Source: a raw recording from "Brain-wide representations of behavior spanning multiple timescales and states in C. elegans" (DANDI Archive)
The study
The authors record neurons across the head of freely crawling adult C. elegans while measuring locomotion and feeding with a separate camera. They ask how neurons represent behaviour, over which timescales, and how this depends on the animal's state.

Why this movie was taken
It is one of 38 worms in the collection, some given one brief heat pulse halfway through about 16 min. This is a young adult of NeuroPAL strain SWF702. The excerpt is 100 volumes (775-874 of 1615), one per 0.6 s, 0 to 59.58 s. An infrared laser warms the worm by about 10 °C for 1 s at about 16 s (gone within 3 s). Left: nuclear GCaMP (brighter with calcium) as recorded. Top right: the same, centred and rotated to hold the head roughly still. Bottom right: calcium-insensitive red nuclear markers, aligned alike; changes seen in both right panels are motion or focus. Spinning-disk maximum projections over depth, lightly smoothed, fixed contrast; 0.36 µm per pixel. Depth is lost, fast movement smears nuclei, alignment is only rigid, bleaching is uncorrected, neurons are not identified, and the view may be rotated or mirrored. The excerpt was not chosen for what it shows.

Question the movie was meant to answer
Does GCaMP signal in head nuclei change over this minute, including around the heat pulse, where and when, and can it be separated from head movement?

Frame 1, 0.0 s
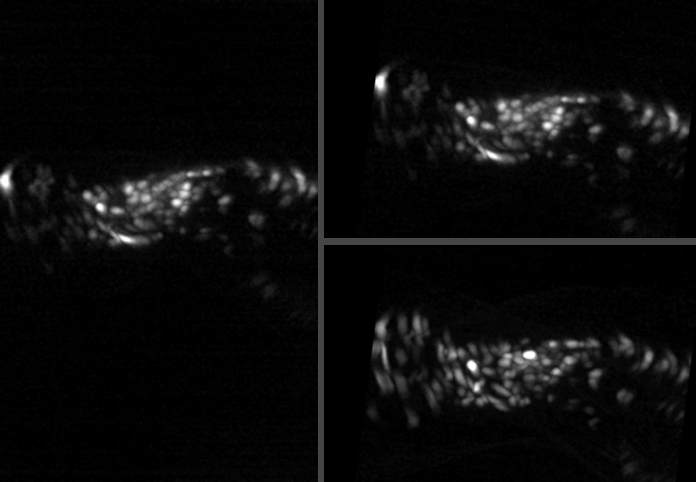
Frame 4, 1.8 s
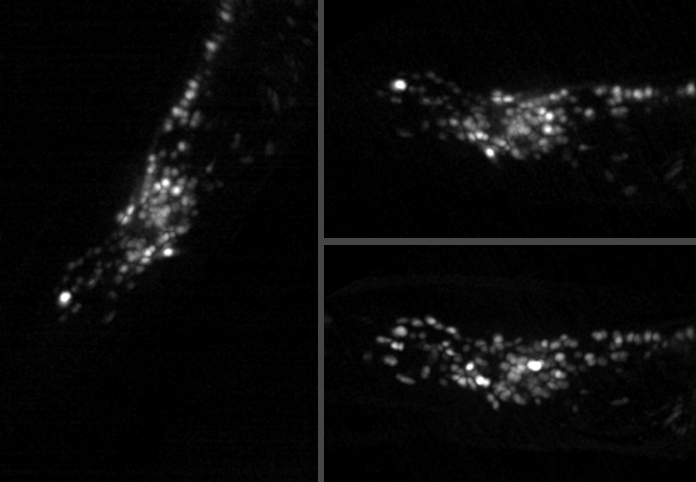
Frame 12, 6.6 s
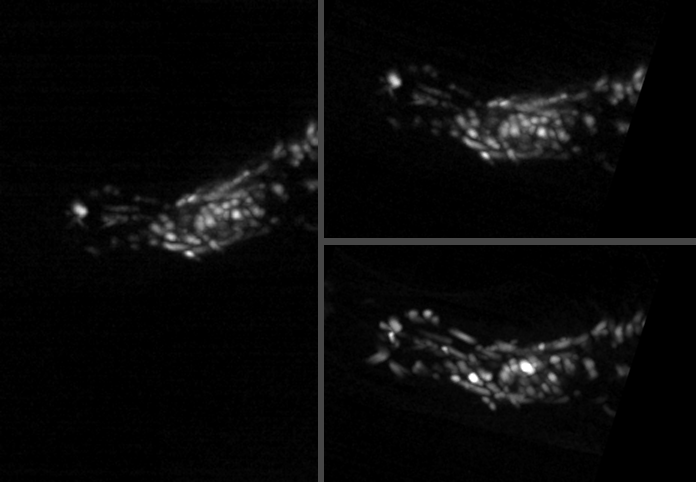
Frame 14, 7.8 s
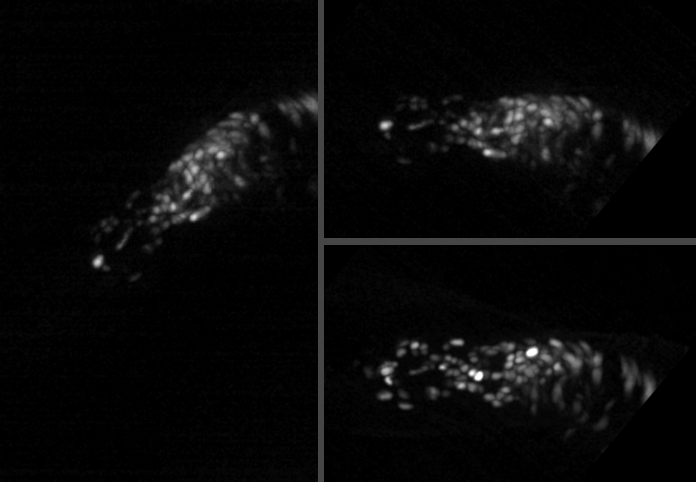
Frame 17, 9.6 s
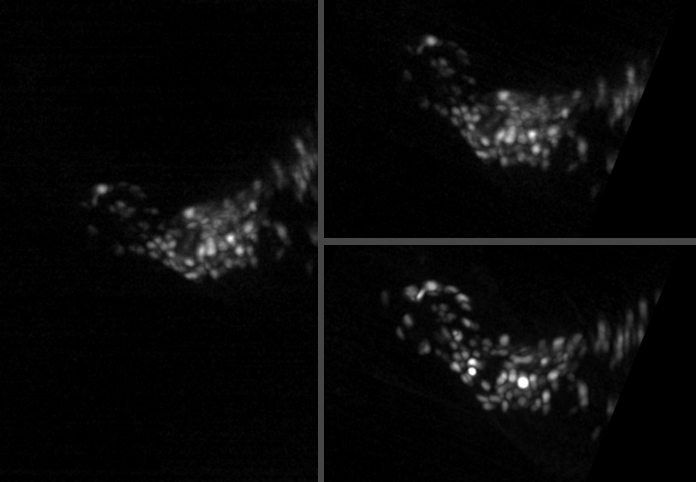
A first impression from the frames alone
A dorsal-side neuron follows the faster forward runs and outlasts the run; RID is a testable candidate. The cell is bright at 0-6 s, loses more than half by about 10 s after the switch to backing, and brightens again by 40-41 s during forward crawling at about 0.09 mm/s. It stays bright to about 46 s although the behaviour record has the worm paused from 42 s. It is not conspicuous during slow forward crawling at 22-28 s. It therefore looks like a leaky memory of faster forward movement rather than a direction switch or a bend signal. In other work the unpaired dorsal-ganglion neuron RID is active in sustained forward runs. If the cord side is ventral, the position is compatible, but identity is a guess.

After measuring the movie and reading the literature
Dorsal head neuron lights up in forward runs
In this worm a neuron on the back side of the head brightens within seconds of forward crawling, stays bright into the pause and then fades; a cell picked at the same place does much the same in four of five other worms, and the pattern resembles what is already published for a neuron called RID, although its identity was not tested.

The tests that would settle this could not be run: reading the NeuroPAL identity, using velocity at frame resolution, and comparing bouts matched for speed, duration and history. What follows is a description of one unidentified cell, with similar cells in other worms.

The observation is real. A nucleus on the dorsal edge of the head ganglia, the anterior of two neighbours, was followed with the red markers. Its GCaMP is near the display ceiling in the opening run (719), about 240 after the worm backs up, 176-240 until 38 s, about 700 within 4 s of fast forward crawling, steady into a pause, then falling with a time constant near 3.5 s, starting about 2 s before the logged reversal. Red medians stay at 534-629. Motion, focus or bleaching would not do this; the depth projection could still hide overlap, and clipping flattens the plateaus.

A cell chosen at the same place behaves similarly in four of five other worms, two of them unheated; the fifth could not be matched. The choice was made by eye in frames where the cell was bright, so it is not blind. Over five worms, 12 of 16 forward/pause bouts reached at least 2.3 times floor. In the nine with a visible onset, 90% of the rise took 4-10 s. The cell stayed high into a pause in three worms.

The signal looks leaky: filtering velocity over 4-6 s raised correlations from 0.29-0.52 to 0.63-0.92 in all five, and head bend did worse. Whether it follows speed or only direction is undecided. A filtered not-reversing signal fits better in four of five and ties in one, but velocity came in 3 s bins, which handicaps it. One pair of equal-length bouts favours speed; a slow bout in 360 with the largest ratio, and a short 0.10 mm/s bout in 370 with almost none, go against it. In 395 the ratio also declined during continuing forward crawling, and before a reversal. So 'memory of faster forward movement rather than direction' is not established. Part of the lag may be indicator kinetics.

RID is plausible (about 50%). Published RID recordings show low activity in reversals, a rise in forward movement peaking with about 10 s lag, and decay after reversals (PMC5120884), and correlation with velocity (PMC6892467). RMED is the main alternative; its published activity follows head bending (PMC4854516). The source paper could not be read.

If RID, this repeats known behaviour. At most, persistence into pauses is new, from three worms with clipped or noisy plateaus. Blunting by heat is unlikely, since heated worm 382 responded fully.

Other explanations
1. Forward speed rather than not-reversing as the input: about 45%, undecided; evidence on both sides above.
2. Another dorsal cell (RMED, ALA, URYD, URAD, dorsal SMD) and not RID: about 50% combined. RMED activity in print follows head bending; this ratio follows it weakly (unfiltered -0.09 to 0.30; filtered best 0.49 in 370, 0.17-0.34 in the other four), but the bend measure is crude, so RMED is disfavoured and not excluded.
3. Held head posture at 41-48 s: about 5%; similar bends at other times without the rise.
4. Motion, focus or bleaching: under 5%; red steady.
5. Another nucleus overlapping in the depth projection, or two nuclei in the two epochs: about 8%; same member of the red pair and at the tissue edge, but depth is lost.
6. Heat-evoked: about 5%; present before heat and in 2 unheated worms.
7. Indicator and nuclear lag making part of the apparent memory: likely contributes, share not measured.

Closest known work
Nearest: PMC5120884 (Lim et al. 2016; opened). RID GCaMP/mCherry is low in reversals, rises in forward movement with a lag of about 10 s to peak, and decays after the switch to reversal. Same: direction, lag, slow decay. Differs: identified by promoter; no heat pulse; persistence in pauses not in the passages read. Left as new: at most the persistence into pauses (3 worms, clipped or noisy) in an unidentified cell.
PMC6892467 (opened): RID rise and fall at direction switches and correlation with velocity, absent after serotonin exposure or in mod-1 mutants.
PMC4854516 (opened): RMED/RMEV calcium correlates with head bending.
PMC7014571 (opened): RMED oscillates with SMDD in immobilised worms.
PMC9882198 (opened): same-lab encoding model with variable timescales.
PMC13277833 (opened): cites RID-dependent raised locomotion after repeated aversive stimuli, and a stable state after one thermal stimulus; RID calcium during heat not found in the passages read.
PMC8139836 (not opened; abstract only): sustained motor-state signal in AIY.

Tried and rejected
Head bend: weak in all five worms (best filtered 0.49 in 370). Motion or bleaching: red steady. Heat as cause: pattern in 2 unheated worms. Rectified speed: worse than signed velocity in 4 of 5 and 0.01 better in 370. 379: cell not matched, excluded. Comparing heights of fast runs: dropped, display clipped in 381 and near the ceiling in 382 and 395. Screen of 65 tracked spots in 381: one other spot correlated 0.77 and six at 0.56-0.71, so forward-linked change is not unique to this cell. Artefact by construction: smoothing, clipping and max projection could shape plateaus or add overlap, but would not make a repeated 3-4-fold change with steady red; the 60 s excerpt leaves only 2-4 bouts per worm.

